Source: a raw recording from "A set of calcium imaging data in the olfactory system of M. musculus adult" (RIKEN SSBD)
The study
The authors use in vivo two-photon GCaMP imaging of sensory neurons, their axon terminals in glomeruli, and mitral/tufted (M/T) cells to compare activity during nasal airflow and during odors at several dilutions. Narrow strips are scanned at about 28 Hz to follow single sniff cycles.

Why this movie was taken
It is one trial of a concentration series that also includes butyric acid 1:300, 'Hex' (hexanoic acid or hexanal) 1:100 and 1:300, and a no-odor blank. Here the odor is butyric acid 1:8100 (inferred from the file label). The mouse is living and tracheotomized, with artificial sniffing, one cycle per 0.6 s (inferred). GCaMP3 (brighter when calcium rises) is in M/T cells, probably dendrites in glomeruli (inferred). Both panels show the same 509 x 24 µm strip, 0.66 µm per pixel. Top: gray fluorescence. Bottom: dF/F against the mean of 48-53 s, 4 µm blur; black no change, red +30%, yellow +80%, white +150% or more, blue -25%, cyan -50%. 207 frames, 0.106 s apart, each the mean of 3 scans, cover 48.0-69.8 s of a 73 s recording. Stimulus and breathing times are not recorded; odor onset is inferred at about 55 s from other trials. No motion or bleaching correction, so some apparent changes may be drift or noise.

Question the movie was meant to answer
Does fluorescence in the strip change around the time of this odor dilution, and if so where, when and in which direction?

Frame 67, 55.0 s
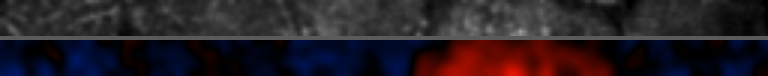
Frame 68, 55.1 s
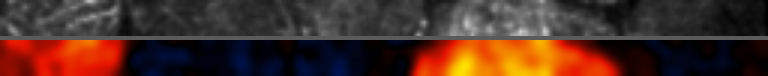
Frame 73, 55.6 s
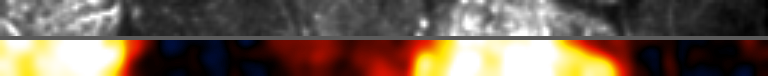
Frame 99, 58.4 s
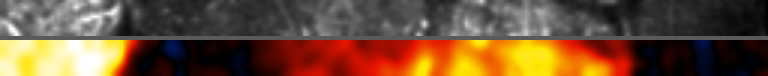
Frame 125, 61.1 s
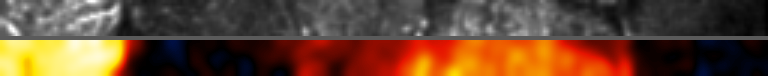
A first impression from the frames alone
Two strongly driven glomerular patches adapt very differently, and the first may respond less to stronger odor. Seen: both reach roughly +150% in places by 55.6 s; the first then sags to about +45-60% by 61.1 s while the end patch holds about +90-130%. From the notes on the other trial, butyric acid at 1:300 raises the first patch by only about 30%, so a weaker stimulus evokes more. Inference: stronger lateral or presynaptic inhibition recruited at high concentration, very fast receptor adaptation or depolarization block, or trial-order effects. A non-monotonic dose response in one glomerulus is the more unusual part.

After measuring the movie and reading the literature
Odor-specific fading in one of two smell patches
In one mouse, two smell-processing patches start equally strongly to faint butyric acid but one fades to about 40% and partly recovers after the odor, and in a single trial with a 27-fold stronger dose that patch responds less, although its unusual resting rhythm in that trial suggests it may not have started from rest.

Not tested: no repeats, trial order, terminal imaging or blockers exist, so all mechanism is inference from one mouse and one trial per dilution.

Seen: butyric acid at 1:8100 drives two patches of presumed mitral/tufted dendrites. The first (R) begins one to two frames before the end patch (L) and both reach about +138% mean dF/F. By 60-61 s R is at +50% and L at +111%. In the unclipped gray panel R keeps 0.42 and L 0.83 of the early response. The sag covers 11 of 11 bins of R, drift is negligible, and R partly recovers after the odor response ends. Bleaching, motion, clipping and three-scan averaging do not produce this.

The best control is the same patch under Hex: it starts similarly and keeps 0.74-0.79. The strong sag occurs in 2 of 2 butyric acid trials and 0 of 2 Hex trials, so it belongs to the odor-patch pairing.

The weaker response to the stronger dose is also present: at 1:300 R reaches +39% and falls to +12%, lower even when scaled to another patch's baseline. That is one comparison of one.

It is not a clean dose response. Before odor at 1:300, R follows the sniff at +68 to +90 degrees in 5 of 5 sub-bins; in the other four trials it is at -105 to -152 degrees in 20 of 20. The odd phase matches R's washout after 1:8100, and L's resting rhythm is nearly absent. Carry-over from an earlier butyrate exposure is the simplest inference, and strip drift is compatible with it. Against it, R's baseline does not decline before odor, and R does not show that phase after 1:300 itself.

R's weak modulation during odor and strong modulation in washout fits a sensitive input that saturates or adapts. Against adaptation alone, the first 1:300 cycle is already weak. Lateral inhibition stays a live rival: more patches are active at 1:300, although R is weak before the neighbouring LM patch has peaked.

In kind this is known. PMC8059884 shows dose-dependent, glomerulus-specific adaptation with loss of inhalation coupling; PMC11908152 shows that non-monotonic glomeruli are common; PMC4585128 shows minutes-long habituation. The likely source paper could not be read. What remains possibly new is a sniff-phase switch at washout: L in 2 of 2 butyrate trials, R in 1 of 2. R's odor-time phase resembles its resting airflow phase, so a true reversal is not shown. Order-balanced repeats with long gaps and recorded airflow would decide.

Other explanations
1. Lateral or presynaptic inhibition recruited at the higher dose (about 30%, may coexist). For: LM goes from 0 to +78% between doses; R and L are in near antiphase during odor; PMC11908152 reports such responses with a model; the weak first cycle needs something other than slow adaptation. Against: R is already weak in the first 1:300 cycle while LM is still rising (57 to 204 gray), though L could act earlier; R sags at 1:8100 where LM is silent. Blockade not testable here.
2. True depolarization block (about 10%, not separable from adaptation). For: recovery in washout. Against: no large first transient at 1:300, unless carry-over masked it.
3. Hex contamination of Bua8100 (about 5-8%). For: R is strongly driven by Hex. Against: R tail 115% after Bua8100 but 15 and -16% after Hex; washout phase (+74 to +97) differs from Hex odor phase (+26 to +55).
4. Focal shift or artefact (about 5% as main cause). Bua300 sits 1.8 display px away, but R structure matches.
5. Mislabelled dilution: not testable; low.

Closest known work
NEAREST: PMC8059884 (opened), glutamate imaging on mouse M/T dendrites. Higher dose turned steady responses into strongly adapting ones, the most sensitive glomerulus adapted more while others facilitated, and inhalation coupling fell with dose. Same: glomerulus- and odor-specific adaptation with weak sniff coupling. Differs: glutamate, repeats; no sniff-phase switch at washout in the passages read.

PMC11908152 (opened): awake M/T glomeruli; nearly half rise then fall with dose, more so if sensitive; trials at least 3 min apart; fall stated not to be rapid adaptation. Same: non-monotonic dose response. Differs: replicated, attributed to inhibition through a model.

PMC4585128 (opened): GCaMP2 glomerular responses depressed for minutes after a 30 s odor, attributed to sensory neurons. Same: makes carry-over plausible. Differs: longer exposure.

PMC7198493 (opened): receptor neurons lacking OMP silenced by sustained depolarization; mechanism precedent only.

PMC6666444 (Lecoq 2009): tried, not available.

Left as new: only the sniff-phase switch between odor and washout, unreplicated.

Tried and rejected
Bleaching (signal recovers after odor); lateral motion (at most 0.4 display px within movies); display clipping (gray panel agrees); indicator or patch-intrinsic decay (Hex holds in the same pixels); raised F0 alone at 1:300 (scaled peak still lower).
Processing: three-scan averaging samples at 0.106 s, about 5.7 points per 0.6 s sniff, so it blunts amplitude but cannot make a seconds-long sag or a phase opposite in one trial only. Excerpting to 48-69.8 s hides anything earlier, including the onset of the odd Bua300 baseline. Per-file gray offset and contrast make absolute gray percentages incomparable with the colour map; ratios are used. Z motion cannot be excluded from a single strip.

